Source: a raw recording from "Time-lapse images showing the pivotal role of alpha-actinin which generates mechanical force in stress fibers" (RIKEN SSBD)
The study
The authors work on the actin crosslinker alpha-actinin in mouse C2C12 myoblasts, comparing cells expressing an shRNA against all four isoforms (knockdown) with cells expressing a non-targeting shRNA. The collection has confocal time-lapses of stress fibers, FRAP of GFP-actin, and 4-hour phase-contrast migration movies on glass or 2.3 kPa polyacrylamide gel.

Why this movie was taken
It is one of several control recordings in the single-cell migration assay. Live cells expressing the non-targeting shRNA were seeded sparsely on fibronectin-coated glass and grown overnight. Single panel, grey phase contrast (Nikon BioStation IM, 37 C, 5% CO2), no fluorescent marker. 25 frames, 10 min apart, 0 to 240 min; 0.441 µm per pixel, field 353 x 265 µm. No stimulus or drug is recorded. Seven focal planes 2 µm apart were recorded; the one sharpest overall is shown throughout, so parts may be out of focus. Contrast is fixed and bright halos can clip; drift and background are uncorrected. Whole-field brightness changes are probably instrumental, and stationary blurred rings or shading probably optical or out-of-focus material (both inferred).

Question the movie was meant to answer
How do control cells on glass move and change shape over 4 hours, for comparison with knockdown cells and with the soft gel?

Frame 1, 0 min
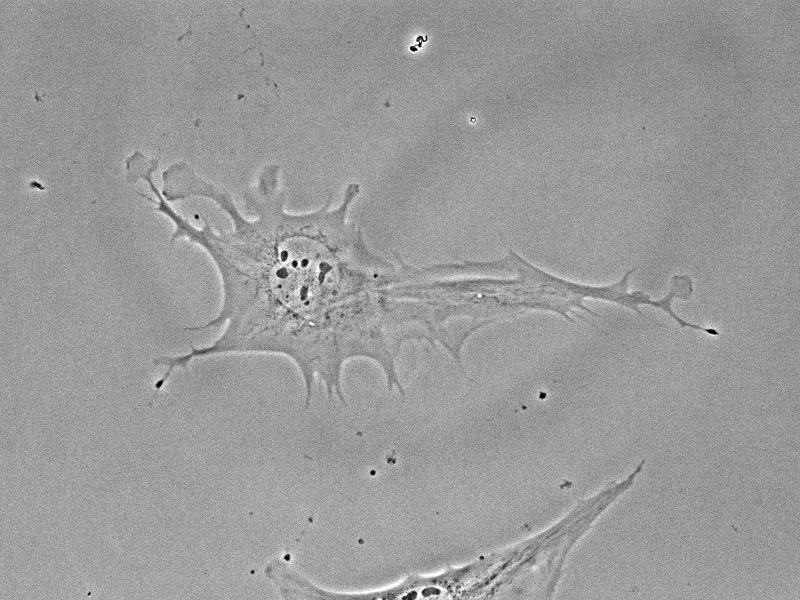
A C2C12 myoblast crawls by pushing out its edge with branching actin, gripping fibronectin through integrin adhesions, and pulling on those grips with myosin II-driven stress fibers. Alpha-actinin crosslinks the actin in these bundles and helps link them to adhesions. This cell carries only a non-targeting shRNA, so alpha-actinin should be intact, and the movie sets the baseline for how such cells protrude, release and move on stiff glass.

At the start the cell is thoroughly spread and under tension, about 260 µm from tip to tip. Its margin bows inward in smooth arcs between pointed attachments, the shape expected when a contractile cortex is held at discrete adhesions. Thin fan-shaped tips on several arms around the nuclear end look like small lamellipodia, so no single front dominates yet. On the other side a long arm carries straight lengthwise fibers, probably actin bundles, and narrows to a thin strand; it could be a trailing tail, but it also bears a small fan, so one frame cannot fix the direction of travel. The large nucleus, with several dense nucleoli and granular organelles around it, looks like interphase, with no sign of mitotic rounding. A second elongated cell, cut off by the field edge, is separate from it.

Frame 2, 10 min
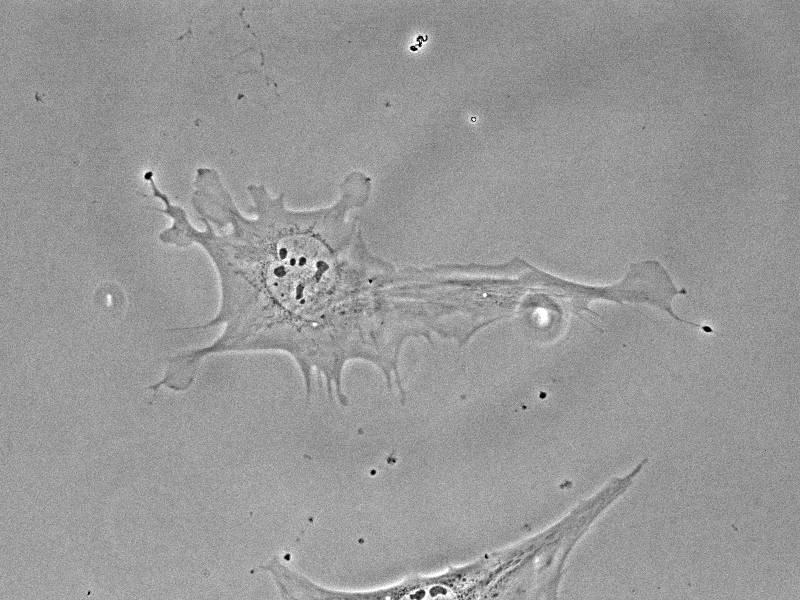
The cell is testing several directions at once. Over ten minutes, arms on opposite sides extend or collapse their lamellipodia while the cell body barely moves. At the end of the long arm, the small fan has broadened into a thin sheet roughly 25-30 µm across, probably driven by Arp2/3-branched actin. That weakens the idea that this arm is simply a trailing tail, although the strand beyond the sheet still ends in a dense knob that has barely moved.

At the nuclear end, the outermost fan has collapsed to a thin strand with a compact knob, probably because its new adhesions failed under tension. Nearby, one narrow arm has opened into a rounded fan, and the lower arm that ended in a knob now carries a small sheet, so arms can re-spread.

The lengthwise fibers and most concave margins persist, and the nucleus shifts only 1-2 µm. This fits a stable contractile core whose opposing pulls nearly balance, with no protrusion yet winning.

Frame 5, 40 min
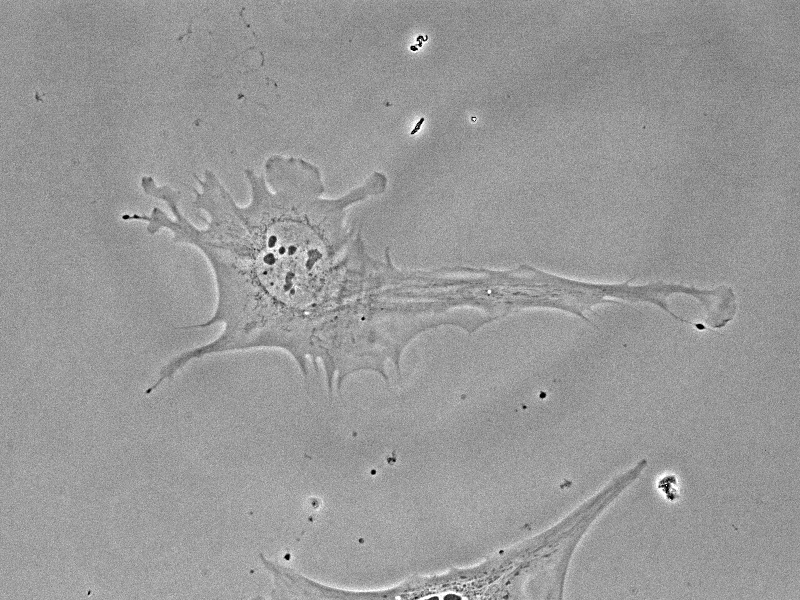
The cell is still being pulled two ways, but its nuclear end has begun to creep forward. The nucleus, with its surrounding organelles, has shifted about 6-7 µm away from the long arm and toward the fan-bearing margin, mostly after 20 min, while debris fixed to the glass stays put. Nuclear movement of this kind usually reflects actomyosin and microtubule forces, which cannot be separated here.

The long arm meanwhile reaches roughly 20 µm farther the opposite way. Its broad sheet narrows into a stalk with a small new fan at the tip, past the nearly stationary knob, so this arm is not behaving as a simple retracting tail. Its lengthwise fibers persist, probably bearing tension between the two ends.

Around the nuclear end, protrusions remain short-lived. The outermost arm fans out, extends until 30 min, then pulls back about 10 µm, leaving a beaded strand. Near the nucleus, a small projection opens into a sheet about 25 µm wide by 40 min. Adhesions that fail to mature probably limit these attempts, so no stable front exists yet.

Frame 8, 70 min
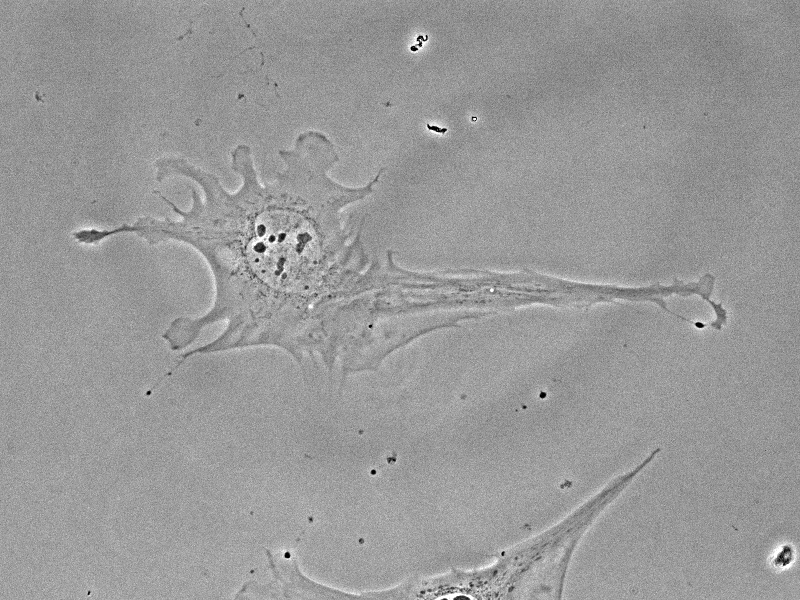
The balance of pulls is tipping toward the nuclear end. The nucleus travels another 7 µm or so, in steps of about 2-3 µm every ten minutes, so the earlier creep was sustained. Its path is oblique: about half of the movement is away from the long arm, the other half sideways, toward the margin whose fans keep reopening. Meanwhile the long arm stops gaining ground: its tip splits, refans, then shrinks to small forks and ends about 4 µm back. Pointed attachments along its lower margin disappear and the edge smooths, probably as adhesions release under myosin II tension. Its lengthwise fibers persist, so it has not let go.

At the nuclear end, the outermost arm gains about 20 µm, spreading as a sheet until 60 min and then condensing into a dense spindle on a thin stalk. The lower arm withdraws along a beaded strand, leaving its knob on the glass as a retraction fiber would, while a neighbouring spike reopens into a fan. The sheet beside the nucleus collapses and regrows. Protrusion is recycled among several sites, so the body advances without one dominant lamellipodium.

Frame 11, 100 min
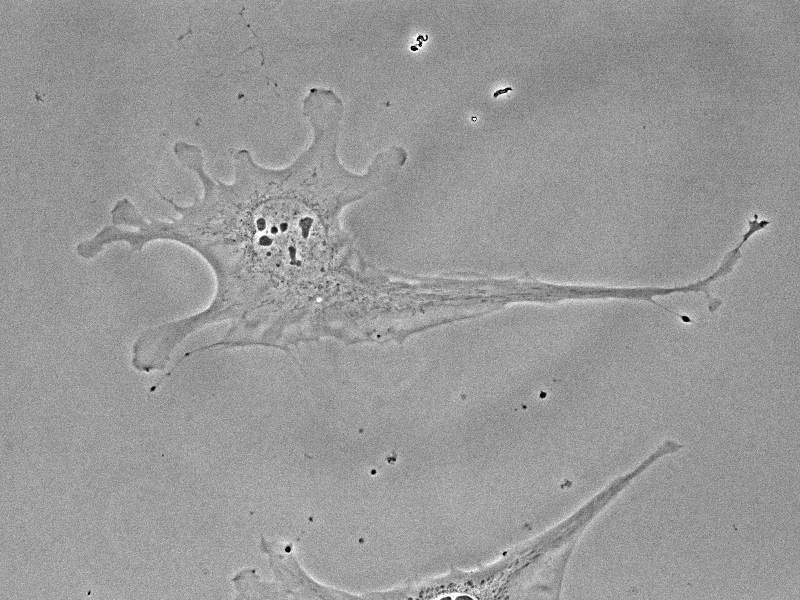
The nuclear end's lead has not held: the nucleus stops moving away from the long arm and drifts about 5 µm sideways, toward the side where two protrusions are growing. It also turns steadily by about 12°, judged from its nucleoli, probably because actomyosin or microtubule motors pull on it unevenly.

Sheets around the nuclear end are now more persistent. One beside the nucleus gains about 20 µm and the lower fan a similar distance, perhaps because their adhesions are holding longer. The outermost spindle reopens, then divides into two small fans without net gain, so its earlier condensation was reversible.

The long arm resumes growth, its tip turning and reaching roughly 35 µm farther before condensing into a dark, forked end. Its shaft narrows and the spikes at its base withdraw, while the old knob is dragged about 6 µm inward, suggesting a slipping or peeling attachment. Still fibrous, the arm probably remains under tension: the cell is stretching in opposing directions, with no settled front.

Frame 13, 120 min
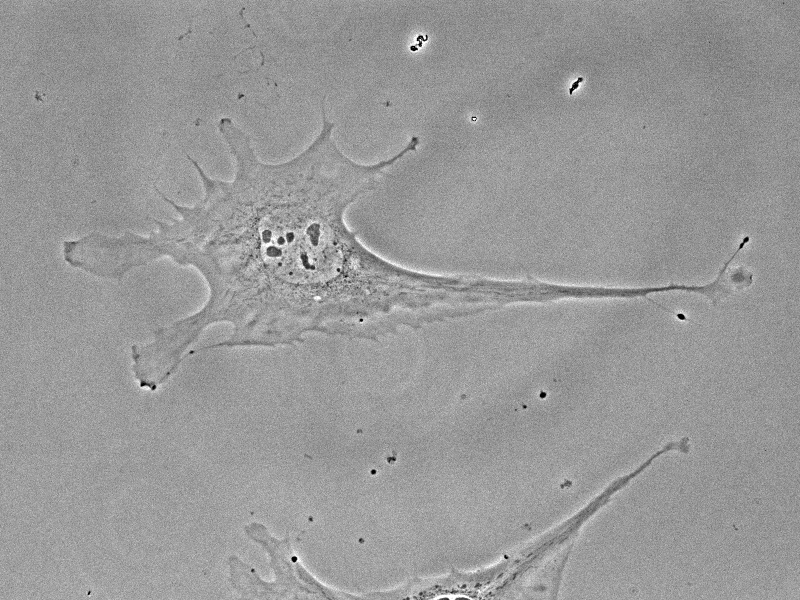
The cell loses most of its foothold beside the nucleus, and its body recoils. The sheet there collapses to a spike by 110 min, leaving only a thin strand, and its neighbour broadens before shrinking to a knobbed stalk by 120 min, so those gains were brief. The ragged attachments in the corner between the nucleus and the long arm also go, and the margin there tightens into a smooth arc, probably as myosin II tension redistributes along cortical actin. The nucleus shifts about 5-6 µm overall. In the first ten minutes it moves nearly 5 µm, mainly toward the long arm and up against the new arc, undoing part of its earlier advance; it then moves another 1-2 µm away from the collapsed sheet. It turns about 9° more, in the same sense as before.

Protrusion moves elsewhere: a small arm gains about 15 µm, and the two outermost fans give way to one broad sheet. The lower fan collapses, then re-spreads as far as its old knob.

The long arm's tip also retreats about 13 µm as a beaded strand, while a round fan opens from its base. Its fibers persist, so the two-way tension continues.

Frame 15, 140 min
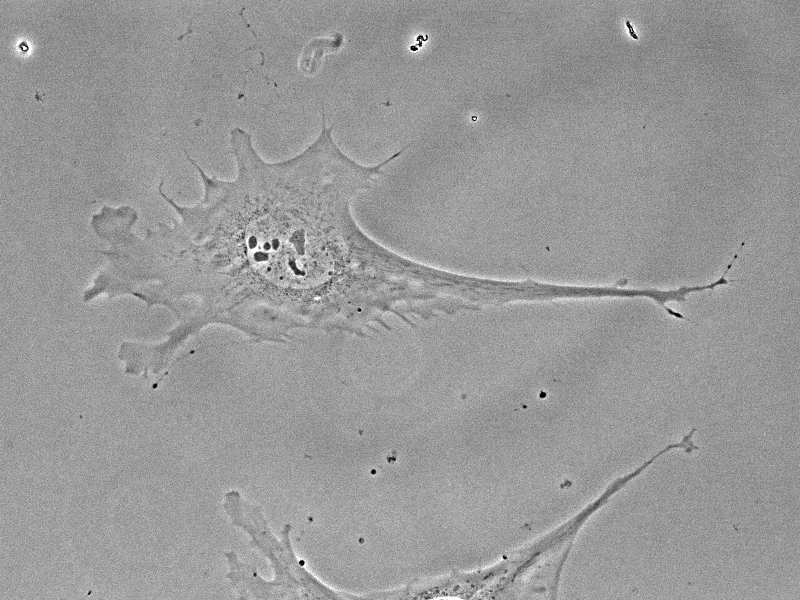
The nuclear end makes its largest advance yet, and the nucleus follows. By 130 min a thin sheet has filled the deep bay between the outermost and lower arms, carrying that margin forward roughly 40 µm, probably by fast Arp2/3-driven assembly anchored from the two arms. The old outermost tip is left as a knob on a strand, which is gone by 140 min as the sheet's edge divides into two lobes. Much of the gained area still holds.

The nucleus moves about 7 µm toward this sheet, slightly more in the first ten minutes, and stops turning. The arc beside the long arm does not follow; it eases about 4-6 µm the other way. The nucleus is therefore being repositioned within the cell, not carried along by a recoiling rear margin.

Elsewhere footholds weaken: the lower arm thins and lengthens, then shortens and refans, leaving its old knob behind. The long arm's round fan collapses to a fork with a beaded retraction fiber, while a side branch thickens toward the older knob. The fibers persist, so polarity now favours the nuclear end, but the tail has not released.

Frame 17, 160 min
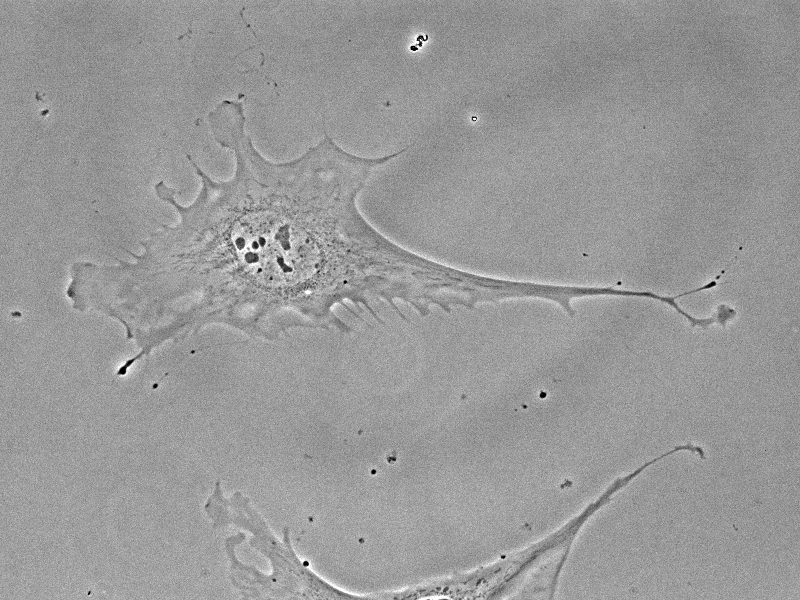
The nuclear end rebuilds its front and the nucleus keeps following, so the polarity that emerged at 130 min is holding even though individual lobes fail. By 150 min one outer lobe has crumpled into a dark ridge where it stood and the other has pulled back, while a sheet fills much of the bay toward the lower arm. By 160 min a new broad sheet extends roughly 20 µm out between ridge and arm, probably on fresh branched actin. The lower arm lengthens about 13-16 µm, then recoils into a dense knob, probably as its tip adhesions failed.

The nucleus advances about 6 µm in two similar steps, turning only about 6°, all in the first ten minutes and in the same sense as earlier. The arc behind it again eases outward by about 4-5 µm, so the rear is not yet retracting. The margin below it sinks between parallel spikes, as if cortex were peeling back between adhesions that still hold.

The long arm has not let go: its side branch opens into a paddle, then a small fan about 20 µm farther out, as the old beaded tip is reduced to a strand. Its shaft narrows but stays fibrous, so the cell still stretches both ways.

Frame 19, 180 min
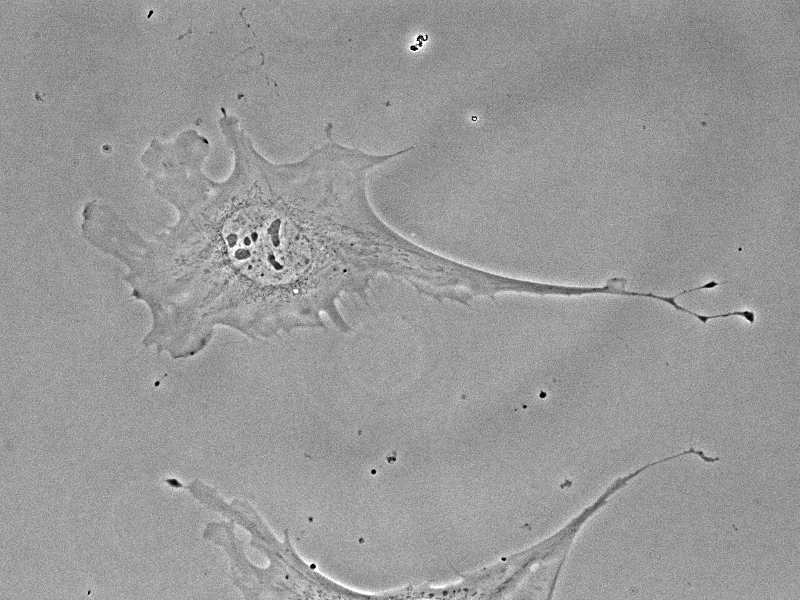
The nuclear end still leads, but its front swings sideways. The sheet rebuilt at 160 min crumples into dark folds by 170 min, then withdraws roughly 25 µm, probably as its adhesions failed under myosin II pull. Neighbouring sites on the side away from the second cell take over: a hooked spike opens into a two-lobed sheet about 30 µm wide, and a new rounded lobe lengthens into a finger. The arm beyond them stretches, then shortens to a blunt stub.

The lower arm's dense knob recoils about 15 µm in the first ten minutes, and the site re-spreads as a fan with a dark edge, possibly a ruffle. The nucleus still advances, but only about 4 µm in two even steps, so the general direction is firmer than any one lamellipodium.

Behind it, most of the spikes under the body disappear as the margin smooths. The long arm's end thins to threads with dense knobs, although one thread extends about 10 µm; the fibrous shaft still holds, so the tail remains unreleased.

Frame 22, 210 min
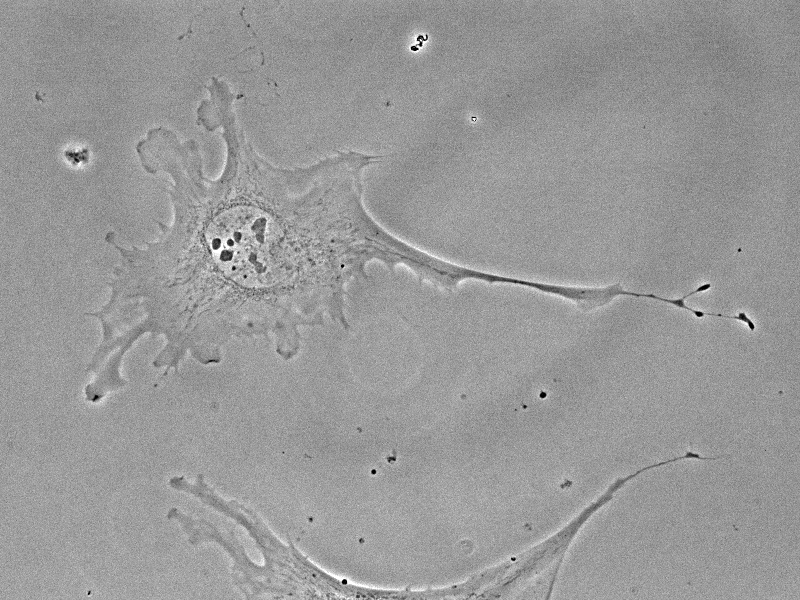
The nucleus keeps moving toward the leading end although no single lamellipodium lasts, which supports a polarity that outlives individual protrusions. It advances about 7 µm, roughly 2 µm in each of the first two steps and slightly more in the last.

The sideways swing toward the side away from the second cell was brief. By 190 min the finger there has collapsed to a strand with a dense knob and the two-lobed sheet to spikes. Protrusion shifts back toward the lower side: two lobes spread, and by 200 min a broad sheet with a dark, possibly ruffled edge fills the bay between them, gaining about 30 µm. It holds only ten minutes before thinning to a narrow arm, probably because few adhesions matured. The upper arm meanwhile lengthens roughly 20 µm and branches, and the collapsed sheet beside it refans.

Behind, an upper rear spike recoils about 12 µm and the long arm's shaft narrows, yet its end knobs barely move and a side fan opens before them. The tail is thinning but still anchored.

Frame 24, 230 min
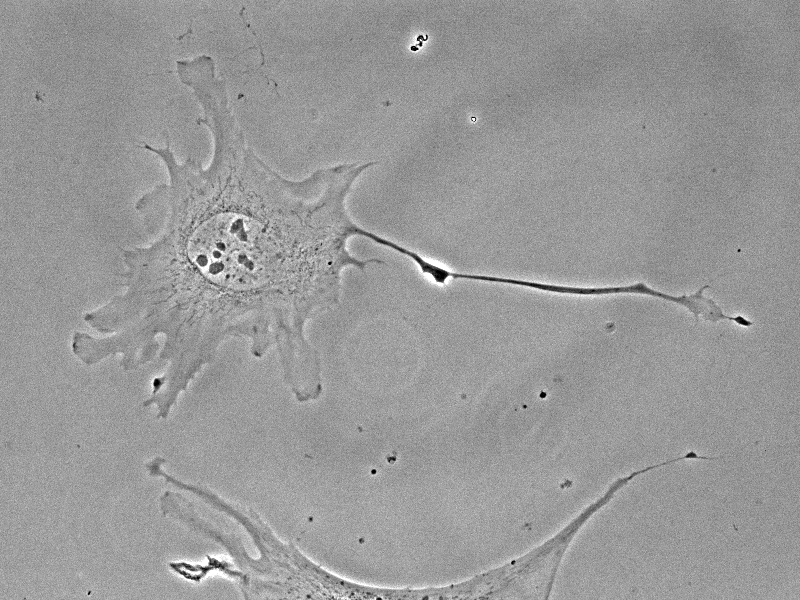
The rear finally gives way at the base of the long arm. By 220 min the broad, fibrous wedge joining arm to body, about 12 µm wide ten minutes earlier, has collapsed to a neck of about 3 µm. Its spiked lower margin is stripped from the glass, and a thick, halo-bright swelling, probably trapped cytoplasm, already sits beyond the neck; by 230 min the whole arm is a thin tether. Probably the adhesions along the base failed under myosin II tension. Lengthwise fibers are no longer visible there, yet the end knob moves only about 2 µm, so release is partial.

The tail can still protrude. A small fan on its shaft is replaced by one about 20 µm farther out at 220 min and about 25 µm farther again at 230 min. These may be separate fans or one travelling protrusion; the spacing fits the 2-3 µm/min of actin waves in neurites [PMC4805541], though ten-minute sampling cannot decide.

The nucleus advances about 7 µm in 20 min, faster than in the preceding half hour, veering toward the lower arms and turning about 20°, perhaps because the rearward pull has weakened. Ahead, one lower sheet spreads then shrinks to a jagged arm, while a neighbouring lobe and the upper arm each lengthen 15-20 µm: protrusion remains dispersed.

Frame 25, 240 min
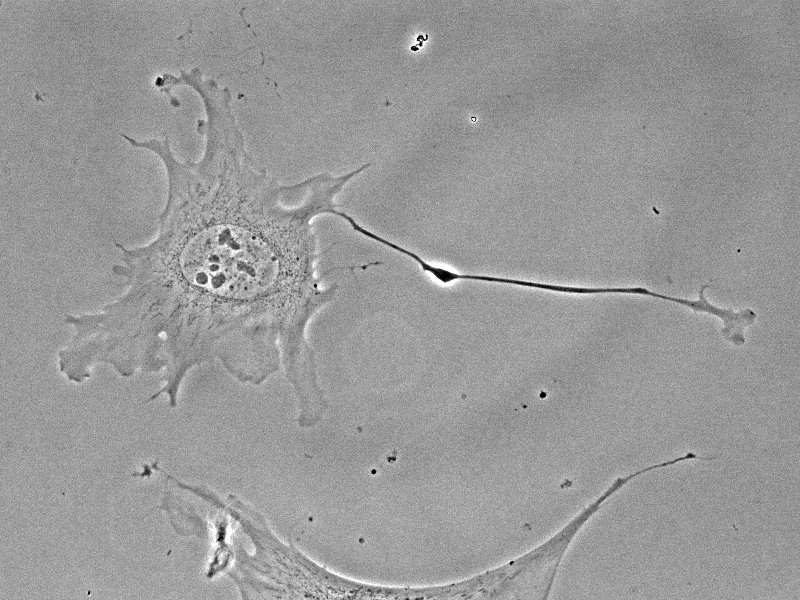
The body keeps pulling free at its rear, while the tail stays attached and spreads again. The margin beside the tether recoils about 12-13 µm toward the nucleus, leaving its lower spike as a beaded retraction fiber, so more rear adhesions have probably failed under myosin II tension. The nucleus moves about 5 µm, its largest ten-minute step so far, mainly toward the lower arms, and turns another 15-20°. The rear edge is now closing in on it.

The tether grows thinner near the body, and its trapped swelling shifts no more than about 2 µm, outward, so it is not draining into the body. The fan just short of the end knob and the knob itself give way to one two-lobed fan at the tip, as if the protrusion seen on the shaft had arrived there; a fresh fan opening from the knob is the alternative. Either way the tail probably still assembles actin, and it holds on.

Ahead, a sheet fills the bay beside the lower arm, gaining roughly 15-20 µm, and that arm lengthens about 12 µm. The upper arm's tip hooks back to a dense knob. The recording ends with this control cell polarized and creeping, but without one stable front or full tail release.

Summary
The C2C12 myoblast moves through a tug-of-war: actin-driven lamellipodia and arms protrude at many sites, adhesions grip the fibronectin, and contraction, presumably by myosin II, pulls on them. From 0 to about 70 min the nucleus crept obliquely, partly away from the long, fibrous arm and partly sideways, while that arm also lengthened. Between 70 and 120 min progress stalled and partly reversed: the nucleus drifted sideways, turned, and fell back about 6 µm toward the arm, mostly by 110 min, when footholds beside it collapsed. At 130 min a sheet gained about 40 µm at the nuclear end, and from then on the nucleus advanced that way, veering toward the lower arms in the last 20 min, although individual lobes rarely outlasted 10-20 min. The rear margin did not follow at first. By 220 min the arm's broad base had collapsed, leaving a narrow neck and a swelling of probably trapped cytoplasm; by 230 min the arm was a thin tether. By 240 min the rear margin had closed in on the nucleus, yet the tail's tip held and spread again. Actin, adhesions and myosin were not labelled, so their roles are inferred from shape and known cell mechanics.

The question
This control cell moves slowly while remodelling extensively. Its nucleus ends roughly 35 µm from its start, after about 65 µm of path at ten-minute sampling, or about 0.14 µm/min net. It changes from a broad body with a fibrous arm (0, 70 min), through a tapering shape with a clearer leading end (140, 180 min), to a compact body on a thin tether (240 min), never settling on one front. The tail tip ends about 18 µm farther out, so the cell stretches as it migrates. Six cells in three other control recordings moved about 5 to 70 µm net in the same time, so this cell is not unusual but the spread is wide. The movie answers the question clearly for this cell and only partly for controls generally; comparison with knockdown or soft gel needs those recordings.

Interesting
1. Between 200 and 230 min small fans appear on the tail's shaft, each farther out than the last, and at 240 min the tip itself fans out beyond a very thin tether. This could be one protrusion travelling at about 2 µm/min, like the actin waves of neurites (2-3 µm/min) [PMC4805541], or separate fans under local control. The successive positions are certain, their continuity a guess. Imaging actin every 30 s, then cutting the tether by laser, would test whether the tip depends on what travels along it.

2. The nucleus turns about 75° in all, in one sense: about 20-25° during 70-120 min, about 6° at 140-150 min and 35-40° during 210-240 min as the rear fails. Uneven actomyosin or microtubule forces could drive this. The rotation is well supported by the nucleoli; a link to tail release is only suggestive, since the first turn came long before it. Cutting the arm early, disrupting LINC complexes, or depolymerizing microtubules would help separate these causes.

3. Sheets repeatedly fill bays between arms (130, 200, 240 min). Arms may anchor spreading, or curved edges may favour actin assembly. The pattern is moderately sure, the cause unknown. Imaging paxillin and Arp2/3, with micropatterned non-adhesive gaps, could distinguish them.

